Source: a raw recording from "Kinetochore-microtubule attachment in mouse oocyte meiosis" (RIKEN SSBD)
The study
The authors ask how the stability of attachments between kinetochores and spindle microtubules is regulated over time and space during meiosis I in mouse oocytes, looking at Aurora B/C kinases and the phosphatase PP2A.

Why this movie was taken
It is one of several recordings of oocytes expressing different PP2A regulatory subunits (B55, B56 or PR72), apparently made so that their locations could be compared. Here the subunit is B55, according to the folder name, fused to three mEGFPs. No drug treatment is recorded. Left panel: confocal fluorescence, a maximum projection of 17 planes 1.5 µm apart, so depth is lost; green is the B55 fusion, magenta is H2B-mCherry (chromosomes). Right panel: transmitted light, middle plane only. The field is 30 µm (0.068 µm per pixel), so only part of the oocyte is seen. There are 57 frames about 15 min apart, from 0 to 839.2 min; three are missing and black. The stage at the first frame is not recorded. Jumps of the whole field are probably the microscope re-centring on the chromosomes. Images are smoothed, gamma 0.8, with fixed contrast for this movie alone, so a weak channel can show mostly background; bleaching is uncorrected.

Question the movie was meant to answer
Where is the B55 fusion relative to the chromosomes, and does this change over time?

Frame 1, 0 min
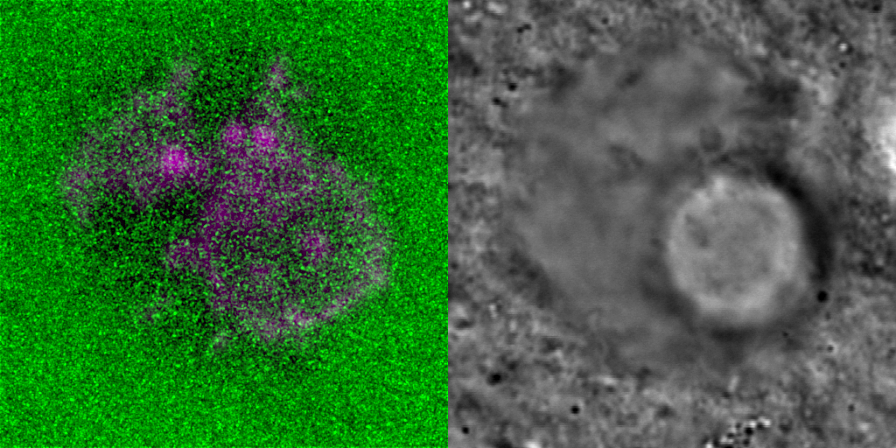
This mouse oocyte is still in prophase I arrest, with an intact nucleus, the germinal vesicle. In transmitted light the nucleus is a smooth area roughly 20 µm across within granular cytoplasm, holding one round nucleolus about 9 µm wide. H2B-mCherry shows chromatin not yet packed into separate bivalents: it is spread in diffuse patches and strands, some apparently draped over the nucleolus, with a few brighter foci that are probably clustered pericentromeric heterochromatin.

The B55 fusion fills the cytoplasm and is much weaker over the nucleus, suggesting that the envelope keeps most of it out. Some of the signal there may come from cytoplasm above and below, included by the projection, so low nuclear levels cannot be excluded. No B55 enrichment on chromatin is evident.

Normally, when arrest is lifted, CDK1 activation breaks down the envelope, chromosomes condense, and a spindle assembles around them. Aurora B/C destabilise incorrect kinetochore–microtubule attachments, while PP2A opposes such phosphorylation; its regulatory subunit helps determine where it acts and on which substrates. B55 is generally known for cytoplasmic mitotic-exit roles, whereas B56 is the classic kinetochore subunit. The test is whether B55 joins the chromosomes or spindle once the nuclear barrier is gone.

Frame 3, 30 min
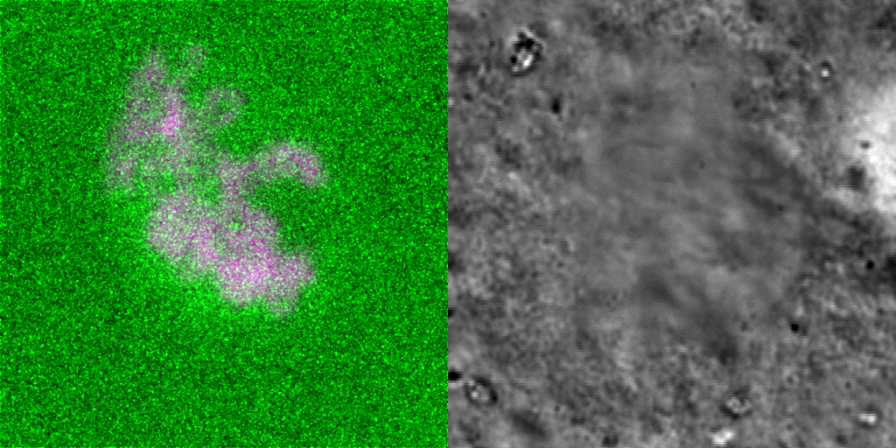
The oocyte has left prophase arrest and undergone germinal vesicle breakdown. The envelope and nucleolus were still sharply outlined at 15 min but are gone by 30 min, so breakdown fell within one sampling interval. This is the switch expected when CDK1 activity rises, disassembling lamina, pores and nucleolus.

The B55 fusion has not only entered the former nuclear space but overshoots there: it averages roughly 10-15% above the surrounding cytoplasm and reaches about 1.5-fold in a crescent along one flank of the chromatin. It is no higher over the chromatin than just beside it, and no kinetochore-like foci appear, so it marks the region rather than the chromosomes. The region is the smooth, granule-poor area in transmitted light. In C. elegans oocytes soluble tubulin and even inert tetrameric GFP concentrate in the nuclear volume at breakdown, probably because organelles are kept out (PMC11222656); that could apply here, with binding to early microtubules or membranes as the alternative. Other B55 oocytes and a B56 oocyte show a similar surplus, so it need not be specific to B55.

H2B-mCherry shows the chromatin gathering into brighter, thicker clumps spanning roughly 17-19 µm, down from about 22 µm, as condensation proceeds; single bivalents are not resolved.

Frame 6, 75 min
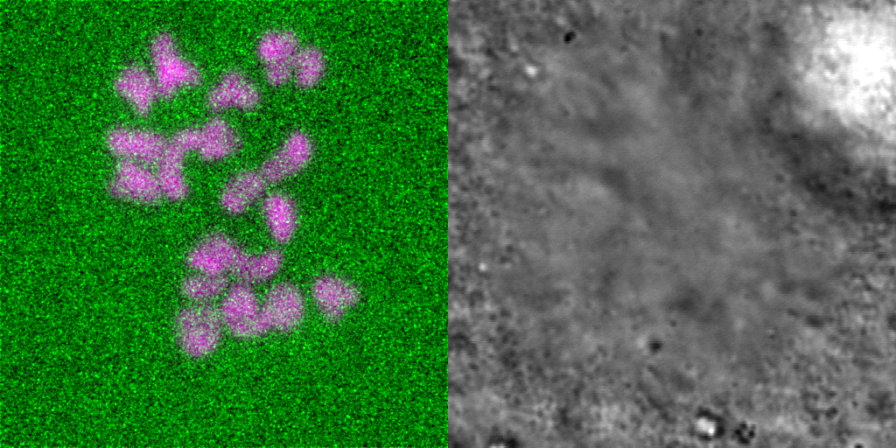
The oocyte has moved into early prometaphase: its chromatin has resolved into compact, separate bivalents. H2B-mCherry already shows this at 60 min. Well over a dozen bodies can now be told apart, close to the 20 bivalents expected in mouse, although some overlap in projection. Condensin-driven compaction probably accounts for most of this, with homologues still held together by chiasmata.

Between 60 and 75 min the bivalents spread apart, the group widening from about 12 to 16 µm with no plate or ring. In other mouse oocytes, microtubules growing around the chromosomes push and rearrange them at this stage, before stable end-on kinetochore attachments form. That probably applies here, but microtubules are unlabelled and no spindle outline is evident in the still granule-poor central region.

The B55 fusion remains diffuse, with no kinetochore-like foci or spindle-shaped enrichment. The brighter flank seen at 30 min has gone, so it marked no lasting association. The overall B55 signal is dimmer, perhaps through bleaching rather than protein loss.

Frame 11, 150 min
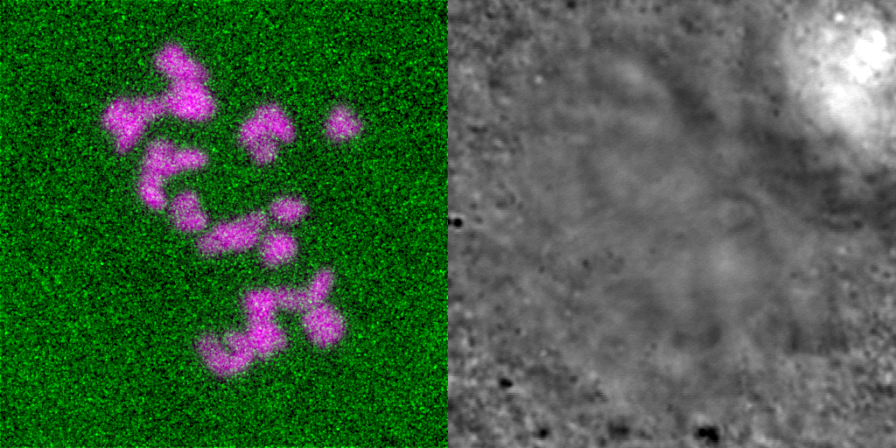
The oocyte remains in prometaphase, and its bivalents are changing places without forming a plate. The group still spans about 22 by 17 µm, so the rapid spreading has stopped. Until 105 min most neighbours keep their relative positions; rearrangement is clearer by 120 min, and by 150 min many bivalents lie along a winding band, with a few set apart. Microtubule pushing and transient lateral attachments probably drive this, along with chromosome motors. In other mouse oocytes bivalents form a belt around the young spindle before congressing; this band could be an early version, but the flattened projection cannot show that.

The granule-poor region now has faint curved streaks in transmitted light, perhaps the growing microtubule mass.

The B55 fusion shows no foci at kinetochores and no enrichment on chromosomes. Its signal keeps falling, and may be slightly weaker around the bivalents than in some of the surrounding cytoplasm. Bleaching could explain the overall loss, while turnover remains possible.

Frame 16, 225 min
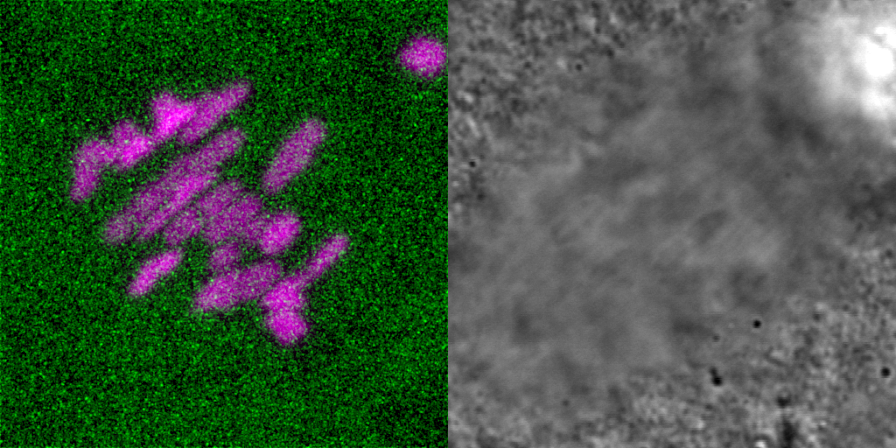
The oocyte has built a bipolar spindle that now pulls on its bivalents from opposite sides. One bivalent had drawn out by 165 min, several by 195 min, and by 210 min most lay stretched and parallel, some over 5 µm long. Transmitted light shows faint streaks along the same axis in a now elongated granule-poor region, probably spindle fibres. Stretching suggests many homologues are bi-oriented, though not that attachments are correct or stable. The earlier band lay roughly across this axis and has shortened from about 24 to 18 µm since 180 min, which supports the belt interpretation.

No plate has formed. One compact, unstretched bivalent moved outward along the axis between 210 and 225 min, probably mono-oriented toward one pole, the kind of error Aurora B/C activity normally helps correct.

The B55 fusion still shows no enrichment on stretched bivalents, at their kinetochore-bearing ends or on the spindle. Tension has therefore not visibly recruited it, although its dim signal could hide small pools.

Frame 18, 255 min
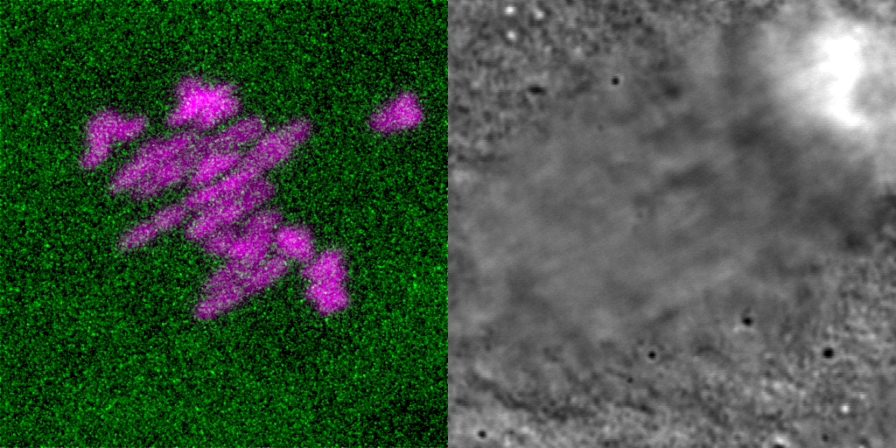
The bivalents are congressing: apart from the outlier, they have drawn closer to the middle of the spindle. At 225 min a stretched bivalent lay well ahead of the group toward one pole; by 255 min none remains there, and many lie side by side in a tighter, still uneven band across the spindle axis. Kinetochore fibres and chromosome motors probably drive this, although neither is labelled.

Long, parallel bivalents still show opposing pulls, while several along the band's edges stay compact or bent and may not yet be stably bi-oriented. The outlier remains separate but has come roughly 4 µm closer to the group. It may have lost or exchanged a polar attachment and begun congressing, as Aurora B/C-driven correction would permit, but spindle tilt or pole movement could contribute.

The B55 fusion remains faint and diffuse, with no detectable recruitment to bivalents or their ends as they gather.

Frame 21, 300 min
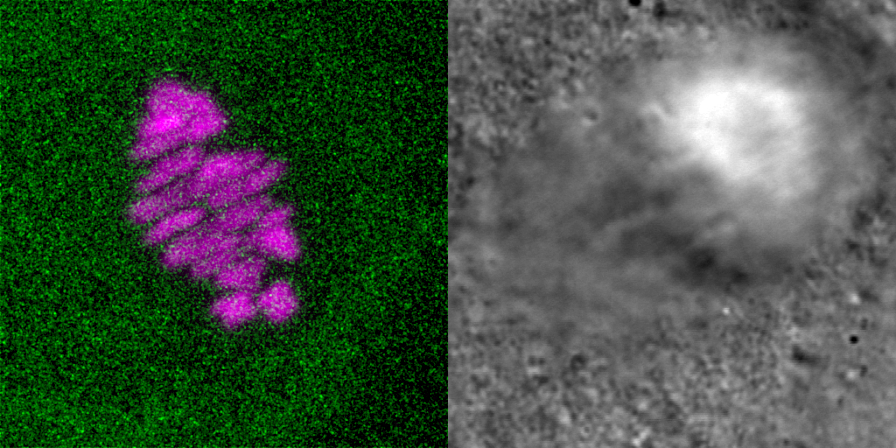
The oocyte has brought its last outlying bivalents into the chromosome band, while also revealing that polar attachments are still being exchanged. The outlier of 255 min is gone from its side of the spindle by 270 min, but a separate bivalent now lies toward the opposite pole; it has stretched along the spindle axis and drifted outward to about 13 µm from the group's centre at 285 min, then joined the band by 300 min. It may be the same bivalent after crossing the spindle, or another that left as the first arrived; 15 min sampling cannot tell. Such reversals suggest attachments releasing and reforming, consistent with Aurora B/C-driven correction.

The band is now roughly 10 µm thick along the axis, with most bivalents parallel: near-metaphase, though not yet a tight plate. Two rounded bivalents at one edge may lack tension or be seen end-on.

The B55 fusion remains faint and diffuse, with no visible recruitment to the outliers or to aligned bivalents.

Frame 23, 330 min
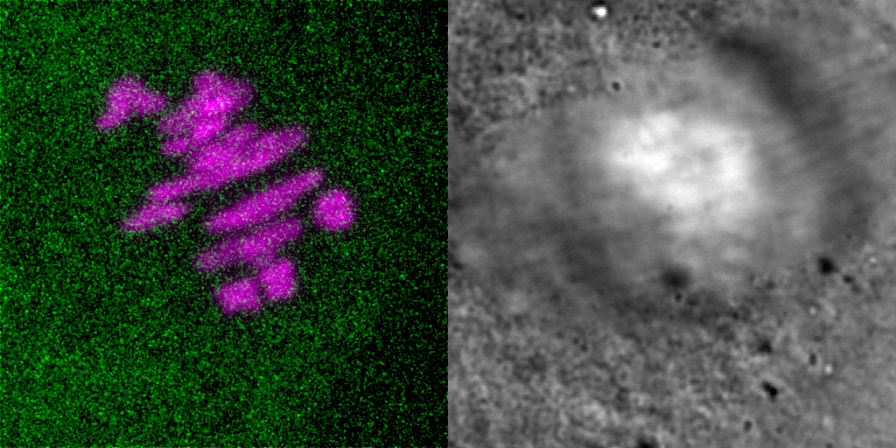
The oocyte has loosened the alignment it had reached, even though its stretched bivalents are under stronger apparent pull. Since 300 min the group has lengthened along the spindle axis from about 11 to 15 µm, already uneven at 315 min, so the near-metaphase band was temporary. Several central bivalents are now thinner and longer, one about 8-9 µm, suggesting firm bi-orientation, although end-to-end overlap could exaggerate some lengths.

One compact bivalent at the band's edge has moved clear toward one pole, while a bent one or small cluster has separated toward the other side. They have probably lost or lack balanced attachments, and continued Aurora B/C-driven release could explain this; spindle tilt may add to the apparent spread. The two rounded bivalents at the far edge persist, still without visible stretch.

The B55 fusion remains diffuse: neither strongly stretched bivalents nor displaced ones visibly recruit it.

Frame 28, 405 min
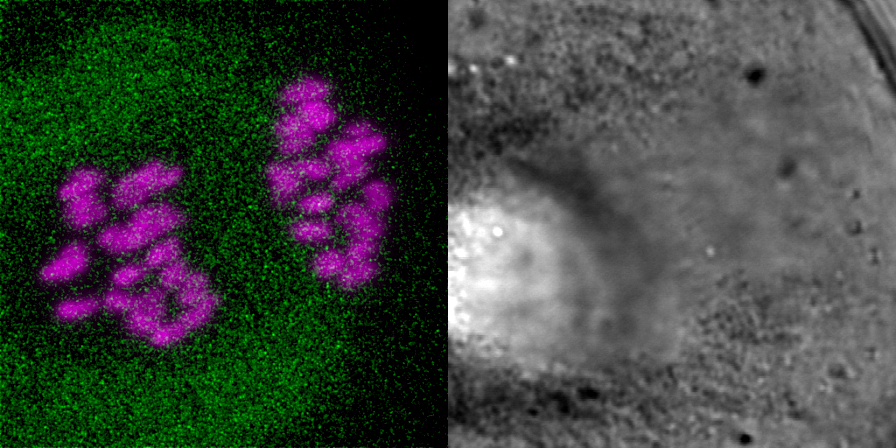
The oocyte has entered anaphase I: its homologues have separated within one sampling interval. The loosened alignment was brief: the group had narrowed along the spindle from about 14 to 11 µm by 345 min, and although the compact and bent bivalents still stuck out at 360 min, both had closed in by 375 min and the band was undivided at 390 min. At 405 min two groups lie about 14 µm apart along the spindle axis, with shorter chromosomes and no evident bridge or laggard between them. Separase has probably cleaved arm cohesin after APC/C destroyed securin and cyclin B1, freeing the chiasmata; the projection is too crowded to count chromosomes in each group.

One group is now only about 5-6 µm from the cortex, which was outside the field until 390 min. The spindle has therefore probably moved outward, by actin-driven migration in other oocytes, placing these chromosomes for a polar body. No furrow is visible.

The B55 fusion between the separating groups is about half as strong as in the granular cytoplasm alongside, suggesting partial exclusion from the spindle region. It is weakest around the inner group, where an out-of-focus droplet overlaps the chromosomes and could displace cytoplasm. Anaphase brings no visible enrichment at chromosomes or midzone, which does not exclude cytoplasmic PP2A-B55 activity in exit.

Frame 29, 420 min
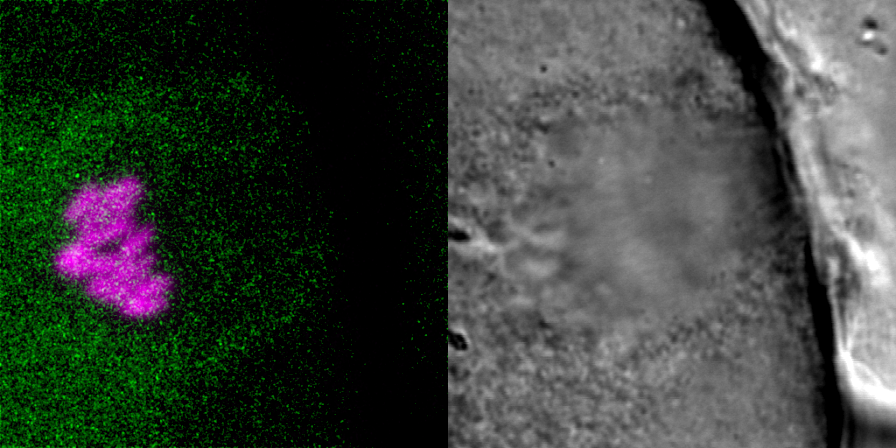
The oocyte is moving from anaphase toward the end of meiosis I: the one chromosome group still in view has drawn into a tight mass about 8 by 10 µm. At 405 min both groups were looser, 12-14 µm long, with individual chromosomes visible. Poleward pulling and chromosome clustering could both contribute.

The field has jumped, and the partner group is now out of the imaged volume, so further separation cannot be measured. A granule-poor, faintly streaked area between the visible group and the surface, about 12 µm away, may be spindle remnant. That would make this the inner group, but identity remains uncertain. Neither a furrow nor a polar body can be confirmed, although the partner may already be in one.

The B55 fusion remains diffuse, brighter in deeper cytoplasm and fading toward the surface. It shows no enrichment on the compacting chromosomes, so this exit stage brings no detectable recruitment.

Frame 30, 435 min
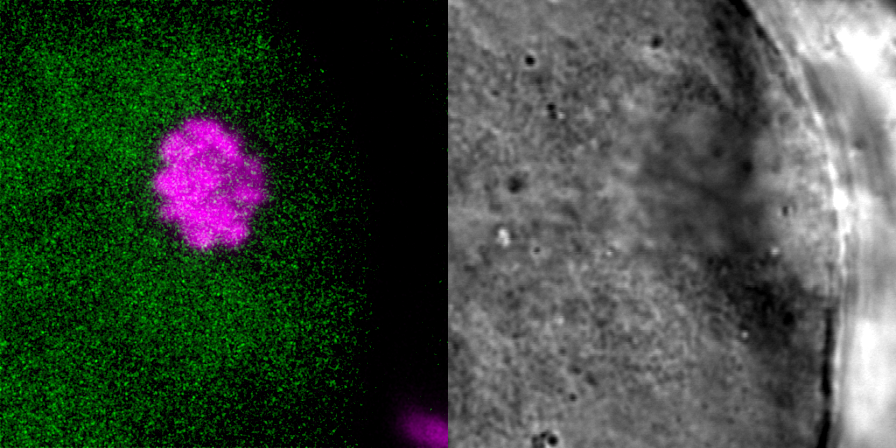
The oocyte has probably completed, or nearly completed, its first division, with one homologue set retained and the other expelled. The partner chromosomes reappear as a blurred H2B-mCherry patch at the edge of the field, about 22 µm from the main group and apparently just beyond the oocyte surface seen in transmitted light. That position suggests a first polar body and strengthens the view that the sharp mass is the inner set, although no furrow or complete polar-body outline is visible and depth is lost.

The retained chromosomes have rounded from an irregular, gapped mass into a lobed cluster about 7.5 by 9 µm, packed so closely that individual outlines are lost. No nucleus re-forms, as expected when mouse oocytes pass directly toward meiosis II. In other mouse oocytes this tightest clustering comes with interkinesis, beginning about 40 min after anaphase onset and including partial decondensation (PMC6680117); the timing here fits, but crowding hides any decondensation.

The B55 fusion is more even around the cluster, except for a dimmer cortical side, perhaps where spindle material persists. It still shows no enrichment on chromosomes, nor any visible accumulation at the presumed polar-body chromosomes.

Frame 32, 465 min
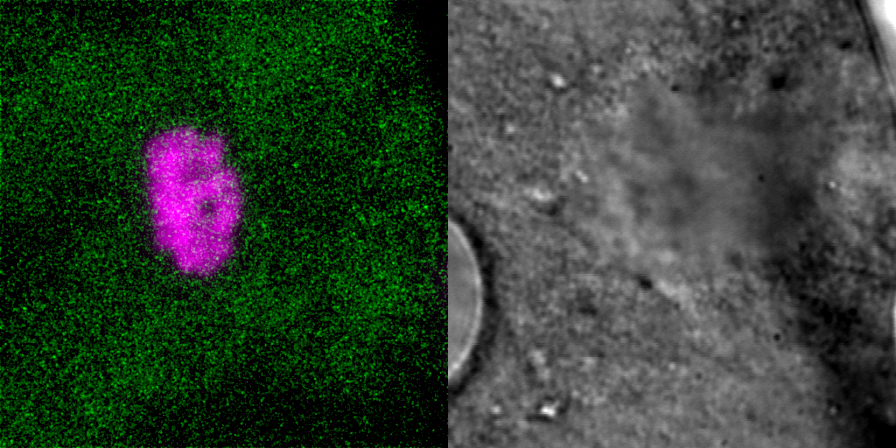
The oocyte is probably in the short interkinesis between its divisions, holding its retained chromosomes as one compact cluster. H2B-mCherry shows that the cluster had become oblong by 450 min, about 6.5 by 10 µm, with its long side roughly parallel to the cell surface; by 465 min it keeps that shape but small gaps appear inside, perhaps the first loosening into separate chromosomes. In other mouse oocytes chromosomes are most tightly gathered at interkinesis, which lasts about 40 min before they individualise (PMC6680117). The oblong shape is not evidence of a plate: no individual chromosomes or clear spindle fibres show how they are oriented, and rotation of the cluster could contribute. There is no sign of a nucleus re-forming.

The granule-poor area now looks broader, covering the chromosomes and extending toward the cortex, which would fit a reorganising spindle. The chromosomes also lie farther from the nearest visible surface, about 16 µm rather than 12 µm, through inward movement or a tilted oocyte. The presumed polar-body set, at the field's edge at 450 min, is almost entirely out of view.

The B55 fusion remains cytoplasmic, patchy and weaker over and next to the chromosomes, with no visible recruitment to them.

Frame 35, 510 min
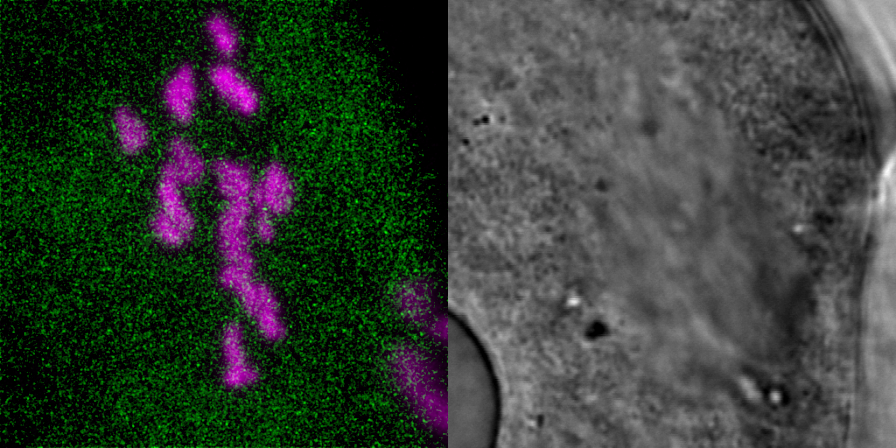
The oocyte is building an elongated meiosis II spindle that is scattering its chromosomes, not yet aligning them. The retained set changed little until 480 min, then drew out to about 17 µm by 495 min and about 25 by 12 µm by 510 min, breaking into separate rods and short chains. The granule-poor area, now long and streaked, runs roughly the same way, so extending microtubules and chromosome motors are probably carrying chromosomes along the spindle. A metaphase plate seen edge-on is unlikely at this length. In other mouse oocytes, entry into prometaphase II likewise sends chromosomes in parallel toward the poles, a few as far as 15 µm from the centre, with no belt stage like that of meiosis I (PMC6680117).

The presumed polar-body chromosomes are again clearly in view, as blurred, condensed pieces at the oocyte's edge, supporting a completed first division.

The B55 fusion stays cytoplasmic, weaker among the scattered chromosomes than in the cytoplasm on either side, as expected for partial exclusion from the spindle, with no kinetochore-like foci during this renewed attachment.

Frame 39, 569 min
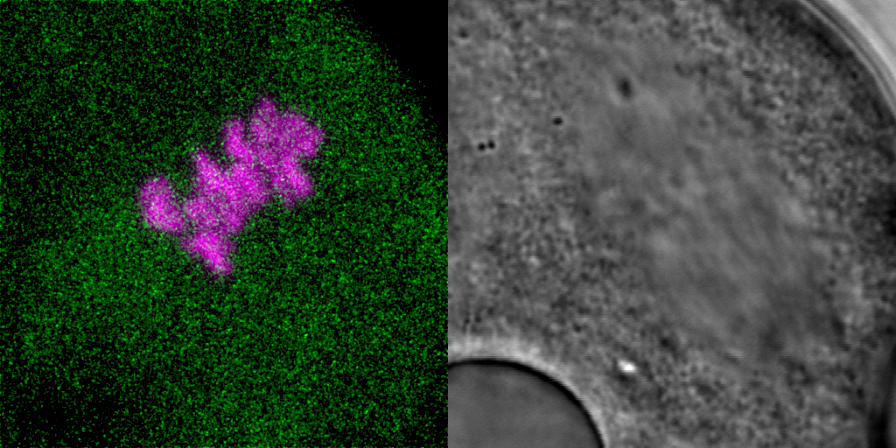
The oocyte is now congressing its chromosomes on the meiosis II spindle, supporting the earlier reading that the scattered state was prometaphase II. The set shortens from about 25 µm to 20 µm by 524 min and 14 µm by 539 min, then tightens more slowly into an uneven band, about 13 by 7 µm at 569 min. It lies roughly across the long axis of the granule-poor, streaked region, as a forming metaphase II plate should.

From 539 min many chromosomes are rods aligned with that axis, consistent with sister kinetochores being pulled toward opposite poles while pericentromeric cohesin, protected through anaphase I, holds them together. Kinetochore fibres and chromosome motors probably drive the gathering. One outlying chromosome joins the band's edge late; another remains nearly separate beside it.

The B55 fusion remains cytoplasmic but not even: from 539 min a patch just beyond the inner end of the band, away from the surface, is about 1.6 times the typical cytoplasm. It lies in granular cytoplasm outside the chromosomes, so local cell contents or thickness may explain it. Chromosomes gain no signal and no kinetochore-like foci appear, so second alignment, like the first, brings no visible recruitment.

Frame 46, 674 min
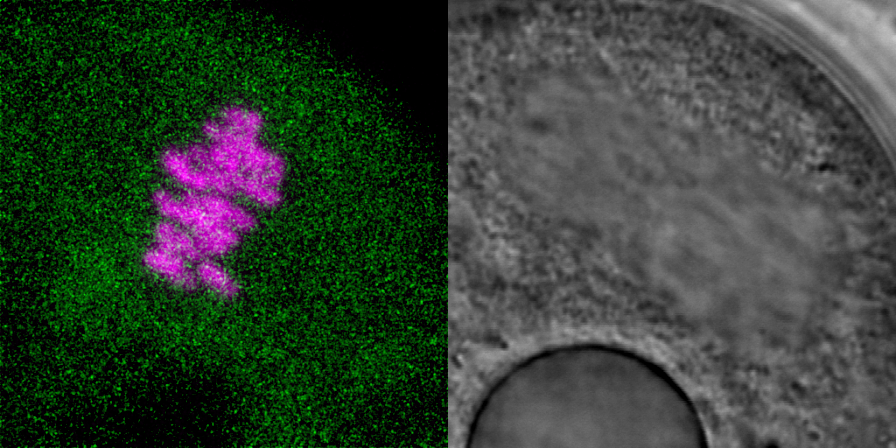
The oocyte completes gathering its chromosomes into a metaphase II plate, then holds them there without dividing. The nearly separate chromosome at the band's edge is still apart at 584 min but has joined by 599 min, when the plate is tightest, about 14 by 5 µm. From 614 min, rods parallel to the spindle axis stick out again and gaps open, leaving a plate 7-8 µm thick. Changing tension or spindle tilt could cause this. The gaps run along the axis, between neighbouring chromosomes, so they do not mark anaphase.

The plate stays across the middle of the granule-poor spindle region as both turn the same way, the streaks by roughly 10-15° and the plate by about 25°, so attachments probably hold the chromosomes in place while the plate becomes slightly oblique. The spindle lies roughly parallel to the surface. This fits metaphase II arrest, normally maintained by Emi2 blocking APC/C until fertilisation, though that is untested here.

The B55 fusion remains cytoplasmic, modestly weaker over the plate and spindle than in the cytoplasm on either flank, with no chromosome or kinetochore enrichment. The brighter patch beyond the plate's inner end persists throughout. The B55-free area nearby matches a large droplet, probably injected oil.

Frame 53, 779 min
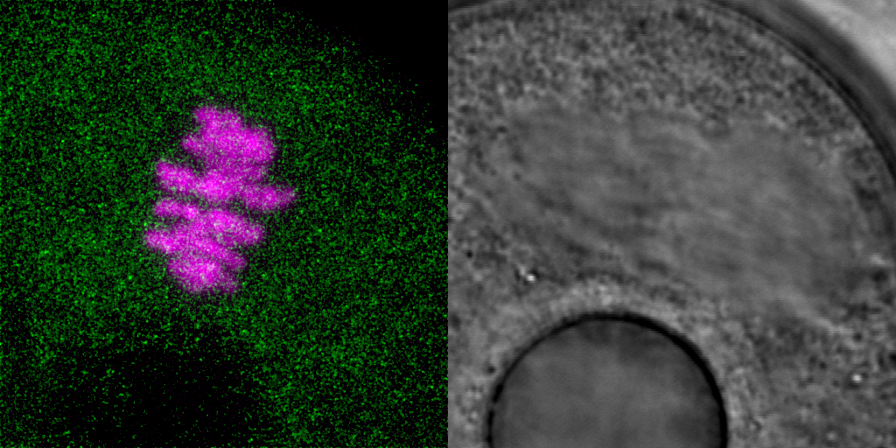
The oocyte keeps its metaphase II chromosomes in a dynamic plate and still does not divide. The plate remains about 12-13 µm long across the spindle, and about three hours after it was tightest at 599 min the sisters have not separated into two groups, which strengthens the case for metaphase II arrest.

Individual chromosomes shift without leaving the spindle's middle. One lies just off the plate's poleward side at 704 min but is no longer separate by 719 min. By 779 min one rod protrudes a few micrometres toward a pole. Bi-oriented kinetochores oscillating on growing and shrinking microtubules probably explain this, although overlap and spindle tilt could contribute. Many rods stay parallel to the transmitted-light streaks, fitting opposing pulls held by pericentromeric cohesin.

The B55 fusion shows no enrichment at chromosomes or kinetochore-like foci. The brighter cytoplasmic patch beside the spindle, near the droplet, holds at about 1.6-1.8 times the typical cytoplasm until about 749 min, then weakens and loses its outline by 779 min. It stays in granular cytoplasm and never becomes chromosome signal, so a local difference in cytoplasm or thickness in the projection is more likely than recruitment.

